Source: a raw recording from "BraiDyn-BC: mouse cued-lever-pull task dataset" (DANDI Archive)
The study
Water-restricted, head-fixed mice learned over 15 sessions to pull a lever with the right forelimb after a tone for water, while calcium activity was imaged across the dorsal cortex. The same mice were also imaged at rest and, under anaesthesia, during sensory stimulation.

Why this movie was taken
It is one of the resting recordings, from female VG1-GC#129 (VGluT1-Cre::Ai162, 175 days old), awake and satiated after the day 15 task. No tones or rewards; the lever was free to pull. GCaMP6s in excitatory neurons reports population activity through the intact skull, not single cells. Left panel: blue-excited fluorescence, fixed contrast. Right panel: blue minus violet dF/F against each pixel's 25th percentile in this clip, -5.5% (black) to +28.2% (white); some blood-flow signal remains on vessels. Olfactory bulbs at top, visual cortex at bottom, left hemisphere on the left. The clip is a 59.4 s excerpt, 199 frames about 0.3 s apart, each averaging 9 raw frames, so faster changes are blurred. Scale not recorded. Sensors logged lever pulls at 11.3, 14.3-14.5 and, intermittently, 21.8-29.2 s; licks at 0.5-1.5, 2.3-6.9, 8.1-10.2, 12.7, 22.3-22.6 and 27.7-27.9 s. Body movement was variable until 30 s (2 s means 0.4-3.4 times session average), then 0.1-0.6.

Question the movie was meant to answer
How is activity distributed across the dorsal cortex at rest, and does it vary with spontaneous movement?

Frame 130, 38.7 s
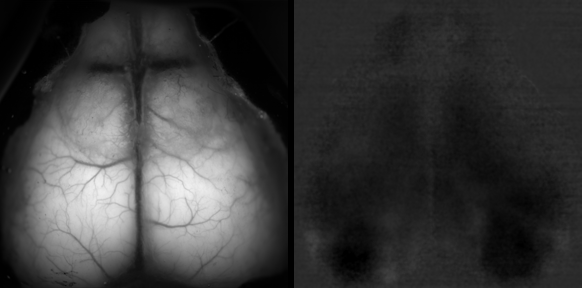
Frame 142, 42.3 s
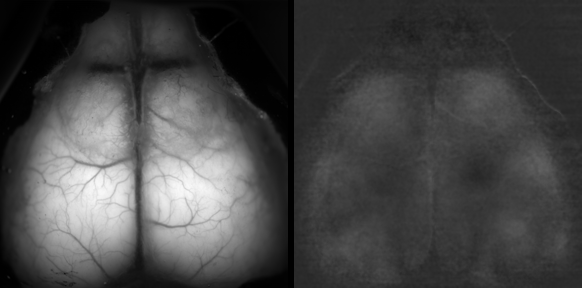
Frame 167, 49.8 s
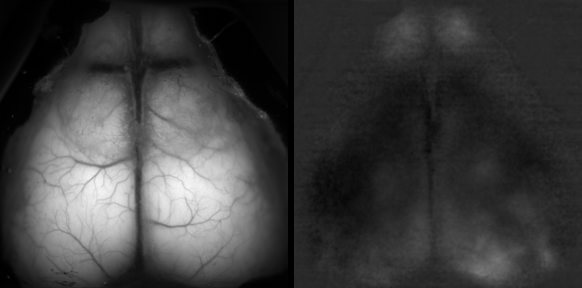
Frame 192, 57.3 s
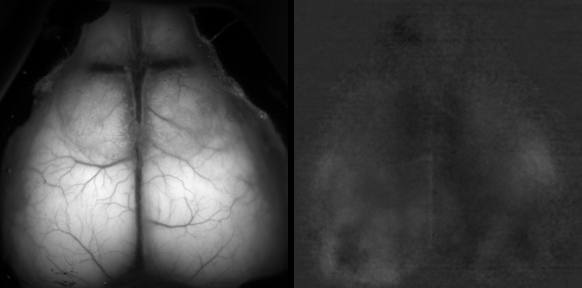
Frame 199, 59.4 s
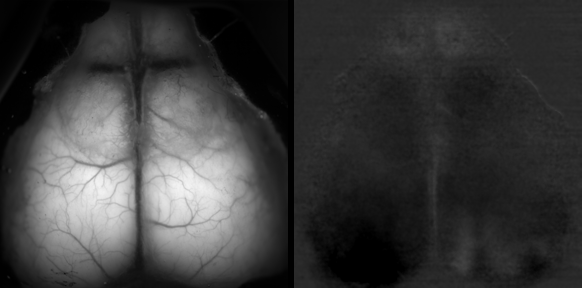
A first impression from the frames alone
Resting visual cortex alternates abrupt volleys with deep, sharply bounded troughs, without logged action. Seen: with the body still, visual cortex jumps at 50.4, 57.0 and 58.5 s, usually more on the left, and falls within 0.3-0.6 s. Deep troughs with matching outlines lie between volleys (54.3-55.8 s). A similar jump occurs at 7.2 s, 0.6 s after a left-sided trough. Known: saccades can drive mouse visual cortex without retinal input (PMC9534749), and GCaMP6s decays slowly, so these falls imply an abrupt loss of firing or another signal source. Inference: eye or eyelid movement, changed light at the eye, or a local up/down-like alternation. Residual blood signal is usually slower than this.

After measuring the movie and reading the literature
Brief visual-cortex bursts without logged action
In a resting mouse, the visual part of the cortex flashed with activity for roughly a third of a second four times in a minute, three of them while its body was still; the cause was not tested, though small eye or face movements are a likely one.

The cause of these events is untested: I had no eye, eyelid, face or raw violet trace. What is seen is that this mouse's visual cortex lit up abruptly four times in 59.4 s. Three events came within 8.1 s near the end, with the body still by 2 s averages; the fourth, at 7.2 s, came between lick bouts with load above average.

Each reached its peak in a single 0.3 s frame and lost at least half of its rise in the next. The late three are 1.7-1.9 times larger on the left; the early one is symmetric. All share one map (r 0.88-0.97): visual areas of both hemispheres plus a weak midline frontal patch.

Blue fluorescence alone carries the jumps, and the violet signal, recovered by subtraction, moves by 2% or less at the peak. A delayed violet fall of at least 2%, as extra blood would give, appears in only 3 of 8 hemisphere-volleys, so I do not lean on it. Apparent image shifts at volleys follow the same brightness slope as in other frames, so they look like registration bias. Averaging nine frames cannot make a jump out of nothing, but it hides the true duration and any 5 Hz structure. The percentile baseline and display floor do shape how deep the troughs look, and a one-minute excerpt cannot fix a rate.

Two parts of the first reading do not hold. Volleys and troughs do not demonstrably alternate here (p 0.32, n = 4), although day 1 of the same mouse does show deeper troughs (p 0.01, uncorrected). An abrupt loss of firing cannot be inferred from decay, because the calcium-free floor is unknown.

Counting all six movies, visual-selective volleys form an outlier class in four, from two of four mice: #129 in three sessions and #53 at rest. They do not in #87 or #127 (outlier counts for #87 in 27). Nor are single-frame jumps exclusive to visual cortex: #53 has frontal ones and #87 somatosensory ones.

Small eye, eyelid or face movements are my leading inference (about 0.5). The rig was dark and shielded, and the nearest paper opened, PMC9534749, shows saccades driving V1 without the retina at about three per minute. Against this, the volleys cluster, and #53 and the task clips run at 6-8 per minute. Internal events, light at the eye and, less likely, epileptiform activity remain.

A lead over action appears on day 6 only, in a window chosen afterwards. The passages I read of the source paper do not describe these events. What is left as new is the cortical map of a known kind of event, to be checked against the dataset's eye video.

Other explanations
(1) Internally generated visual event (up/down-like or 5 Hz bout), about 0.25. For: spontaneous 5 Hz bouts occur in awake V1, median 540 ms (PMC12894671, 36); trough excess on #129 day 1 (p 0.01, uncorrected; 21). Against: no trough excess in the main clip or #53 (p 0.32 each). Nine-frame averaging would hide 5 Hz.
(2) Changed light at the eye, including blinks, about 0.15. For: both hemispheres, visual-specific. Against: darkness and shielding (14, 17). Direct test (eyelid video, light log) not possible here.
(3) Epileptiform events of GCaMP lines, about 0.05. For: brief, over 10%; #53 also shows 7 left frontal jumps above 5% and #87 somatosensory ones to 8.5% (37), and #127 has events shared with frontal cortex (11). Against: such events are mostly antero-lateral, typically absent or small in visual cortex (PMC5604087, 16); the authors report none (14); in the main clip somatosensory and frontal jumps stay at or below 2.6% (37).
(4) Haemodynamic, motion or display artefact, about 0.03. For: apparent shifts of 0.05-0.2 px at volleys (15); raw blue background outside the brain rises 2.5-4.6 units at 3 of 4 volleys (SD 1.5; 15), plausibly scattered brain light, untested. Against: the shift follows the same brightness slope in other frames (-0.0096 v -0.0088 px per %; 22); jumps are confined to visual areas.

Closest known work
Nearest: PMC9534749 (opened): saccades drive V1, also without retinal input, in head-fixed mice. Same: visual cortex, brief, similar rate to the main clip. Differs: electrodes with eye tracking in V1. Left as new: only the dorsal-cortex map of untracked events (bilateral visual plus weak midline frontal). Also opened: PMC10506534, saccade-responsive cells across mouse visual areas, also on a grey screen; two-photon. PMC9905016, small movements predict V1 activity without stimuli. PMC12894671, spontaneous 5 Hz V1 bouts by voltage imaging. PMC5604087, epileptiform events in GCaMP lines. PMC9671502, self-initiated lever pulls; visual cortex was the least predictive area, against the day 6 lead below. Two searches for saccade-related dorsal-cortex maps (18, 28) returned none in their listings, which does not show that none exist.

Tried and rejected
Body twitch: apparent shift steps reach the 74-99th percentile at volleys (15), explained by a brightness-linked slope shared with other frames (22). Alternation: main p 0.32, #53 p 0.32, #87 p 0.11 (2 crossings); day 1 p 0.01 and day 6 p 0.06 go the other way, uncorrected (21). Action lead: day 6 only (21, 27). Tone response: day 1 jumps at 3.6, 25.8 and 36.6 s lie at tones, three of six tones have none, and rest has no tones (11). Kinetic argument: depends on an unknown floor (12). Display saturation 0.03% white, 0.36% black in the right panel; no repeated frames (8).

